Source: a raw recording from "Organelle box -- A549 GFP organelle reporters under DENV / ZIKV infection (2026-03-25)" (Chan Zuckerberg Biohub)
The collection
Live A549 human lung adenocarcinoma cells, each well carrying one GFP-tagged organelle marker, were imaged in 3D every 6 hours on a spinning-disk confocal, either uninfected (two wells) or infected with Dengue or Zika virus. With this marker there are 17 uninfected fields (wells A4, B4), 9 Dengue (C4) and 9 Zika (D4).

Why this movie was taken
It is one uninfected control field, well B4, for comparison with infected wells; nobody chose it for what it shows. Left panel: GFP-tagged SLC3A2, a plasma membrane marker, normally a maximum projection; GFP was not recorded in any of the four frames here, so this panel is black and says nothing about the marker. Right panel: label-free phase, one plane, reconstructed from brightfield. There are only 4 frames, at 0, 6, 12 and 18 h after the first; filming began a few hours after virus was added to the infected wells. Scale 0.353 µm per pixel. Cells can move, divide or detach unseen between frames, and one plane misses what lies above or below it. Drift and focus were not corrected. No channel reports infection, and fields of one well may overlap.

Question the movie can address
How do the number, shape, arrangement and visible texture of uninfected cells compare across the four time points in phase?

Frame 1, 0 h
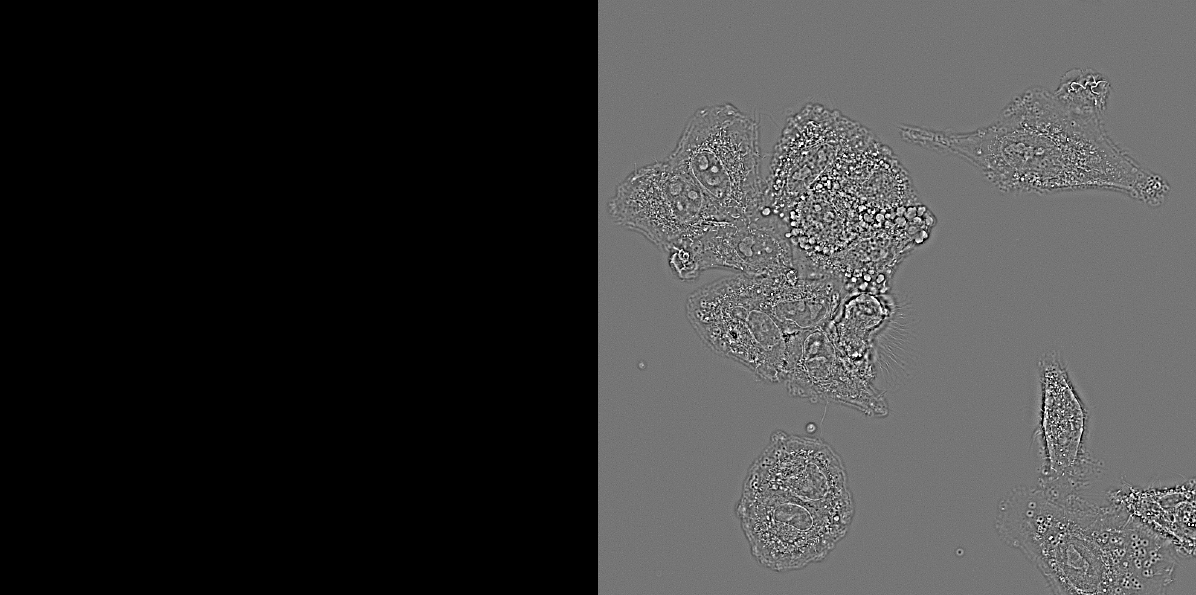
These are A549 cells, a lung adenocarcinoma line that grows as adherent epithelial islands and, in other cultures, divides roughly once a day. SLC3A2 normally sits in the plasma membrane, where it partners amino-acid transporters and supports integrin signalling, but GFP was not recorded here. Phase instead reports refractive-index differences from nucleoli, nuclear envelopes, granules and cell edges. Without virus, the field shows how much cells vary by themselves over 18 h, the baseline for judging Dengue or Zika effects.

The culture is sparse, with plenty of free substrate. About ten cells form a central island, while a spread, polarised cell extends long processes nearby. Most cells look to be in interphase, with intact nuclear outlines and, in many, prominent nucleoli, the sites of ribosome production. Two nuclei share one compact outline below the island, probably recent sisters or a binucleate cell.

The cells are already heterogeneous. Several in the island are packed with round, dense bodies, possibly lipid droplets or lamellar-body-like vesicles; the larger spheres at their margin could be blebs, suggesting stress. A thick neighbour has left a fan of fine fibres on the substrate, most likely retraction fibres from a withdrawn edge; one frame cannot distinguish migration, mitotic rounding or early detachment.

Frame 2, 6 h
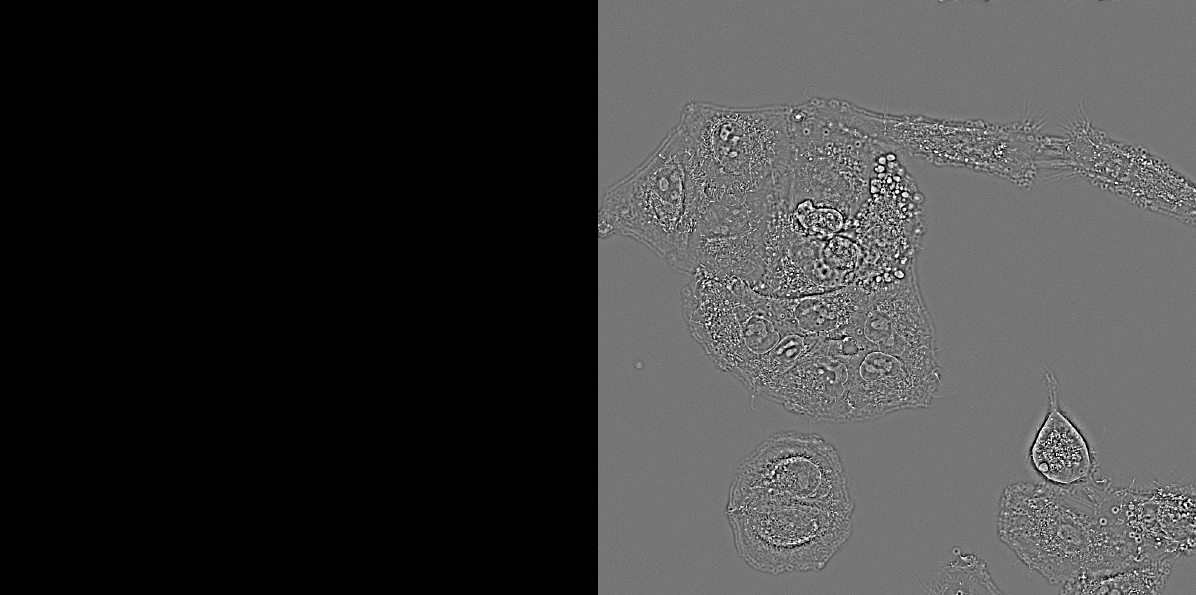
Over six hours the loose island has closed into a more continuous sheet: its cells have spread and filled the gaps between the left-hand group and the granular cells, as migrating epithelial cells do when they re-form contacts. The thick cell beside the retraction fibres is gone, and two flat cells with clear nuclei occupy its place. This fits mitosis and respreading of daughters, but division was not captured and neighbours could have moved in.

The polarised cell has been replaced by two elongated cells joined end to end by fine fibres, either separating sisters or a migrant meeting another. The nearer one now abuts the island, so contact is spreading beyond the original group.

Fewer cells look granule-packed, although nuclei in this part of the island are also fainter, so focus may contribute. The remaining large spheres lie inside a thin margin, which favours vesicles or droplets over the blebs I suggested, unless that margin belongs to a flat neighbour. Two touching compact bodies, each roughly 15 µm across, lie nearby; one carries a bleb-like knob and the other sits beside a nucleus and a vacuole. They may be dying or engulfed cells, or newly divided sisters not yet respread.

A seam now favours two cells in the lower pair. The spindle-shaped cell has contracted to a teardrop, perhaps rear retraction or early rounding.

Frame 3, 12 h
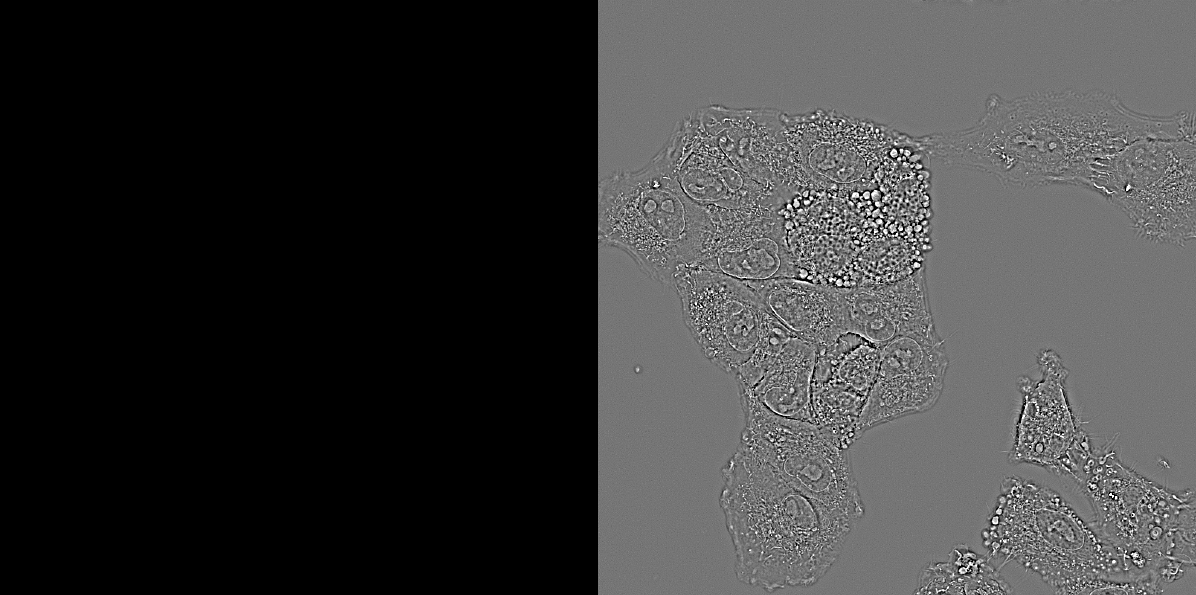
Migration and spreading are still enlarging the island. The lower pair has extended toward it and now meets it, making one sheet; their two nuclei remain, but the seam between them is no longer clear. The joined sheet shows about 18 nuclei, against about 14 in island and pair together at 6 h (the compact bodies not counted), so division or arrival has probably added cells. A thick, granular cell is now wedged between flat neighbours in the lower island. The elongated cells beside the island have broadened, and fine fibres have given way to an interdigitated border. This is a maturing contact, which sisters re-forming a junction would make as readily as unrelated migrants.

The teardrop cell appears to have re-spread with a lobed tip. That fits a migration cycle, but a division completed within the six hours is not excluded, because another cell now lies beside it, joined by thin strands.

The vesicle-packed state has expanded again, reversing the decline I noted. Two or three domains are crowded with spheres up to about 2.5 µm across, and the two compact bodies are no longer visible there. A cell outside the island is now rimmed with spheres too. Vesicle or lipid accumulation could explain this, but spheres crowd the domains' outer edges, so blebbing on thick, stressed cells is again plausible; a shift in focus could also contribute. Either way, this texture occurs without added virus. No mitosis was captured.

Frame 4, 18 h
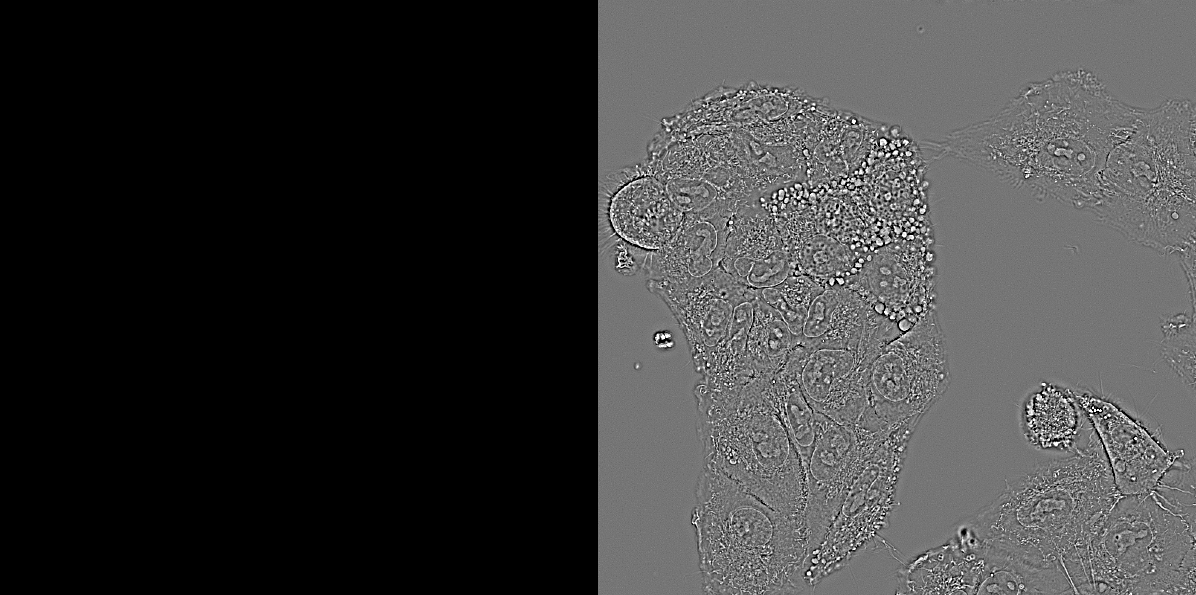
The island is still growing: about 24 nuclei are now visible, against about 18 at 12 h. Spreading nearly keeps pace, so area per nucleus has fallen only slightly, although many nuclei in the middle are narrower and closely packed. Unseen divisions probably contributed, though arrivals could too. At its left edge, a flat cell has apparently rounded up to about 25 µm, with a smooth, taut outline, radiating retraction fibres and no nuclear envelope. A band of short rod-like bodies, roughly 10 µm long, crosses its interior and looks like condensed chromosomes gathered on a plate. It is probably in prometaphase or metaphase, though only a DNA marker would prove it.

A second rounded cell stands near where the lobed-tip cell was, next to a spindle-shaped cell; either could be its continuation. The round one's rough, knobbly surface leaves mitosis, detachment and death all possible.

In the lower pair, the nuclei have moved apart and a seam runs between them, supporting two cells rather than one binucleate cell.

The sphere-rich cells of the island have persisted and now show nuclei with nucleoli, arguing against overt death. Spheres line their borders, keeping blebs or peripheral vesicles plausible. Outside the island, a flat cell without a sphere rim lies where the rimmed cell was, so this state may be reversible, if it is the same cell. Uninfected cells therefore also round up and carry spheres, so neither alone would indicate infection.

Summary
A549 cells build epithelial sheets by spreading, crawling into contact and dividing. At 0 h, about eleven nuclei lay in a loose island beside a compact two-nucleus pair. By 6 h, the island had closed its gaps; two flat cells occupied the place of a thick cell that had left retraction fibres, possibly its daughters. By 12 h, the lower pair had met the island, and two elongated neighbours had exchanged fibre-like links for a broad, interdigitated border. By 18 h, the joined sheet held about 24 nuclei, and a rounded cell at its edge contained a band of rod-like bodies resembling chromosomes on a metaphase plate, the best sign of division here. Counting island and pair together, nuclei rose from about 13 to 24. A549 cells elsewhere divided every 21.1 h on average [PMC4964947], so division alone could supply such a rise, though arrivals are not excluded. An isolated spindle-shaped cell apparently contracted to a teardrop at 6 h and re-spread at 12 h; whether it became the rounded cell or the spindle-shaped one near its place at 18 h is unresolved. Sphere-rich cells occupied one side of the island throughout. GFP was not recorded, so nothing was learned about SLC3A2.

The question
The movie answers this partly. Number: nuclei in the island plus lower pair were about 13, 14, 18 and 24 at the four times, although overlap and the single plane make counts approximate, and two compact bodies at 6 h are left out. Shape: cells spread and flattened by 6 and 12 h; at 18 h many nuclei were narrower and two cells were rounded. Arrangement: loose groups became a continuous sheet, whose visible area grew from about 10,000 to 16,000 µm², nearly in step with nuclear number; by 18 h it reached the edge of the field. Texture: spheres seemed fewer at 6 h, expanded at 12 h and persisted at 18 h, with focus a possible contributor. Six-hour gaps leave most divisions, deaths and identities unresolved, and one field cannot define the uninfected range.

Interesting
1. Spheres stay concentrated in one part of the island, and cells there show nuclei at 18 h; a cell outside it was also rimmed with spheres at 12 h, and a flat cell without them lay there at 18 h. Sphere-rimmed cells with clear nuclei occur in the other uninfected well too. This could be a lipid- or vesicle-rich state, possibly inherited, or surface blebbing that can be long-lived or transient. Long-term A549 cultures do accumulate lipid droplets and later multilamellar bodies [PMC5085087]. Persistence of the texture is fairly certain; identity is not. Lipid dye, a membrane marker and z-stacks would separate these, and frequent imaging would show inheritance.

2. Two compact bodies lie among the island cells at 6 h and are not recognisable there at 12 h. They could be engulfed dying cells, cell-in-cell structures, newly divided sisters, or rounded cells that re-spread or left. Confidence in engulfment is low. Minute-scale 3D imaging with membrane, lysosome and caspase reporters would test it.

3. Some nuclei look paired or indented: a large and a small outline adjoin at 12 h, and a nucleus curves around a round body at 18 h. This could mean binucleation, nuclear lobing, an internalised body or overlapping cells. The shapes are moderately clear, their cause is not. DNA, lamin and membrane labels in 3D would distinguish them.

